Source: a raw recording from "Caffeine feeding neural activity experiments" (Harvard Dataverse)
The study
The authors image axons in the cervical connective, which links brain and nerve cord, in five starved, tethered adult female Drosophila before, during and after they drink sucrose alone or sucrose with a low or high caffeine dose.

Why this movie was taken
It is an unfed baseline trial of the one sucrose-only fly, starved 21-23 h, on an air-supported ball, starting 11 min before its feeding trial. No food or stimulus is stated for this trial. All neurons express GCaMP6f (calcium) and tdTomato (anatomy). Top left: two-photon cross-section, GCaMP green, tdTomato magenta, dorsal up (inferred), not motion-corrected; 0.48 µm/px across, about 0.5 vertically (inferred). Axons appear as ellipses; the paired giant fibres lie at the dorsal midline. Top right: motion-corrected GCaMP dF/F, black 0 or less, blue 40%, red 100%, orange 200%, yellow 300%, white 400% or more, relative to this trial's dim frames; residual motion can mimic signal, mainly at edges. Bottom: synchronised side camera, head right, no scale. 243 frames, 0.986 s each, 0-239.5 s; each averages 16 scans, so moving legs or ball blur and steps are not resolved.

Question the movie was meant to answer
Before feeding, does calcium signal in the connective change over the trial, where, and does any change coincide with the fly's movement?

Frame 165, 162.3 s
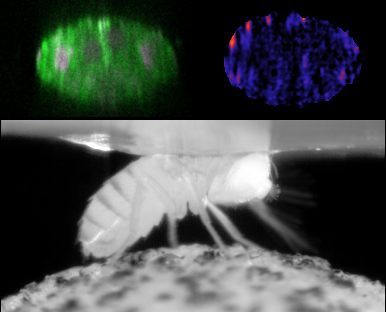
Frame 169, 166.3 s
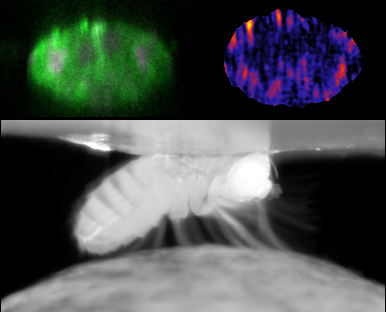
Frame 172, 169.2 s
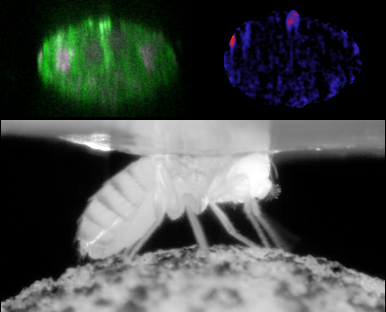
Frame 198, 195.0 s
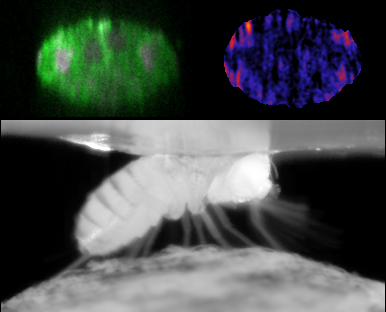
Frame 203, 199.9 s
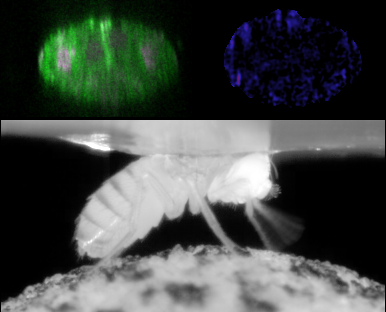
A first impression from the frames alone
Dorsolateral axons stay active, and can peak, after walking stops while the forelegs sweep high. Seen: at 162-165 s and 205-207 s the ball is sharp and the middle and hind legs are planted, but the forelegs sweep at head height and the inner dorsolateral axons stay bright. They reach about 400% at 205.9 s, above the preceding walking. Low foreleg movements (191, 207.8 s) leave them near baseline. tdTomato is steady at the site at 205.9 s. Inference: this is a command or feedback channel for foreleg reach, head grooming or vigour, not for walking. Arousal remains possible.

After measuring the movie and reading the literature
Neck axon fires with walking and foreleg sweeps
In one tethered fly, a small spot of nerve fibres linking brain and nerve cord that lights up in walking also lit up, usually less strongly, in 6 of 7 brief bouts when the forelegs swept at head height and the ball was still, while a neighbouring walking-active spot stayed dimmer.

Tests the claim needs but cannot have here come first: sub-second timing, tracked forelegs with head contact, and cell identity. Frames average about one second and the label is pan-neuronal, so cause and mechanism are untested.

The neck connective carries axons between brain and nerve cord. After two still minutes this fly alternates walking with bouts in which only the forelegs move. In frames 166-168 and 208-210 the ball is sharp, the middle and hind legs are planted, and the forelegs fan out at head height. In 2 of 2 bouts, 6 of 6 frames, an inner dorsolateral spot is above its still range and at least twice as bright in dF/F as its outer neighbour; that holds in only 3 of 21 walking frames. Raw GCaMP at the site rises 1.4- to 3.4-fold while tdTomato is flat or lower, so focus or bulk movement does not make the signal. It could still widen the gap between the spots, because sweeps pull the tissue (r = 0.71) and the outer spot is at the mask edge. Time averaging hides steps and could mix brief walking into a sweep frame, but the ball texture stays sharp.

Two parts of the claim fail. The first bout precedes walking, so 'after walking stops' is wrong for it. And the spot is not a non-walking channel: it saturates in walking, ball movement is its best predictor, and only frame 209 exceeds the walking median. Foreleg height adds little to absolute inner signal (unique R2 0.003-0.016). It predicts the inner-outer difference in 3 of 3 movies of this fly, but also the ventral ROI in one and the right dorsolateral ROI in another. In the later movies the inner spot is also often twice the outer in walking (49 of 162, 53 of 165 frames).

Over three movies of one fly the pattern holds in 6 of 7 bouts, 11 of 13 frames, weakly in the later two. Two other flies do not show it, with too little still baseline for a firm negative. The claim is therefore no wider than one fly.

The best reading, about 60%, is one or more axons active in several foreleg-using states, including walking. The nearest work opened, PMC10076225, already describes foreleg ascending neurons active in walking, pushing and grooming. Descending head-groom axons fit less well, as they lie mainly ventrally (PMC9605690). What is left as new is small: one dorsolateral site separating from its neighbour in sweeps. The source passages read do not discuss it.

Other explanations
1. General arousal, effort or body-movement signal (about 20%). For: whole-connective dF/F is also up (18% against 5% still), and ventral and right ROIs follow height in some models. Against: the outer and right ROIs do not rise with the inner at frame 209.

2. Displacement, focus shift or imperfect registration as the main cause (about 8%). For: r = 0.71 with height; the outer ROI is at the mask edge, so misregistration could lower it. Against: raw GCaMP rises while tdTomato falls or is flat in 6 of 6 frames; displaced walking frames with lower forelegs (8) have outer 240% and inner at least twice outer in only 1 of 8; displacement with forelegs low and no walking mostly gives inner near 0 in the later movies. It may still exaggerate the inner/outer gap.

3. Walking drive during braced or abortive walking (about 7%). For: high forelegs also occur within walking. Not resolvable at 1 s.

4. Head-grooming descending axons (about 5%). For: forelegs at head height. Against: those lie mainly ventrally, and dorsal ones encode walking (PMC9605690).

5. Slow decay after walking: rejected as sole cause. Frames 164-168 precede walking; frame 209 rises after the ball stopped.

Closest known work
Nearest: PMC10076225 (passages opened). Ascending neurons; SS42740 'foreleg ANs' are active in walking, pushing and grooming, SS25469 'eye groom ANs' only in eye grooming. Same: connective cross-section, an axon class active in walking and in non-walking foreleg behaviour. Differs: sparse lines and pose tracking; here pan-neuronal, one site, one fly. Left as new: only that a dorsolateral site in a pan-neuronal recording can separate from its walking-active neighbour in foreleg sweeps.

PMC9605690 (passages opened): about 60% of descending neurons encode walking, spread dorsally; about 15% head grooming, mainly ventral. Same preparation; groom position does not match.

PMC9411199 (source, passages opened): see above.

PMC6197219 (passages opened): nerve-cord maps for walking and grooming; dorsal moonwalker ascending neurons active when all six legs push. Here the other legs are planted.

PMC4599031, PMC6395010 (abstracts only): antennal-grooming command circuit; brain-wide activity rises in walking and not grooming.

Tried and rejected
- Needed but not runnable: unaveraged timing, 3D foreleg tracking with head contact, sparse-line identity.
- Calcium decay as sole cause: rejected by order of events.
- Focus or displacement as cause of the raw rise: rejected for 6 of 6 main-movie frames by tdTomato.
- Foreleg height as a predictor of absolute inner dF/F: almost no unique variance.
- Generality over flies: not seen, weak baseline.
- Left-edge raw tracker was crude, often landed on the tdTomato-rich tract, and showed only small, tdTomato-like rises in frames 166-168 (GCaMP x1.06-1.25, tdTomato x1.10-1.23); the rigid-alignment test replaces it.
- Raw check in other6 landed on a different, lower site (54, 43) and is not counted; its GCaMP rises are small (x1.07-1.42), so that movie's repeat rests on dF/F alone. In other5 the raw site matched (GCaMP x1.72, 2.35; tdTomato x0.94, 0.93) but still GCaMP varied (SD 0.32).
- One script failed on syntax and was rerun.

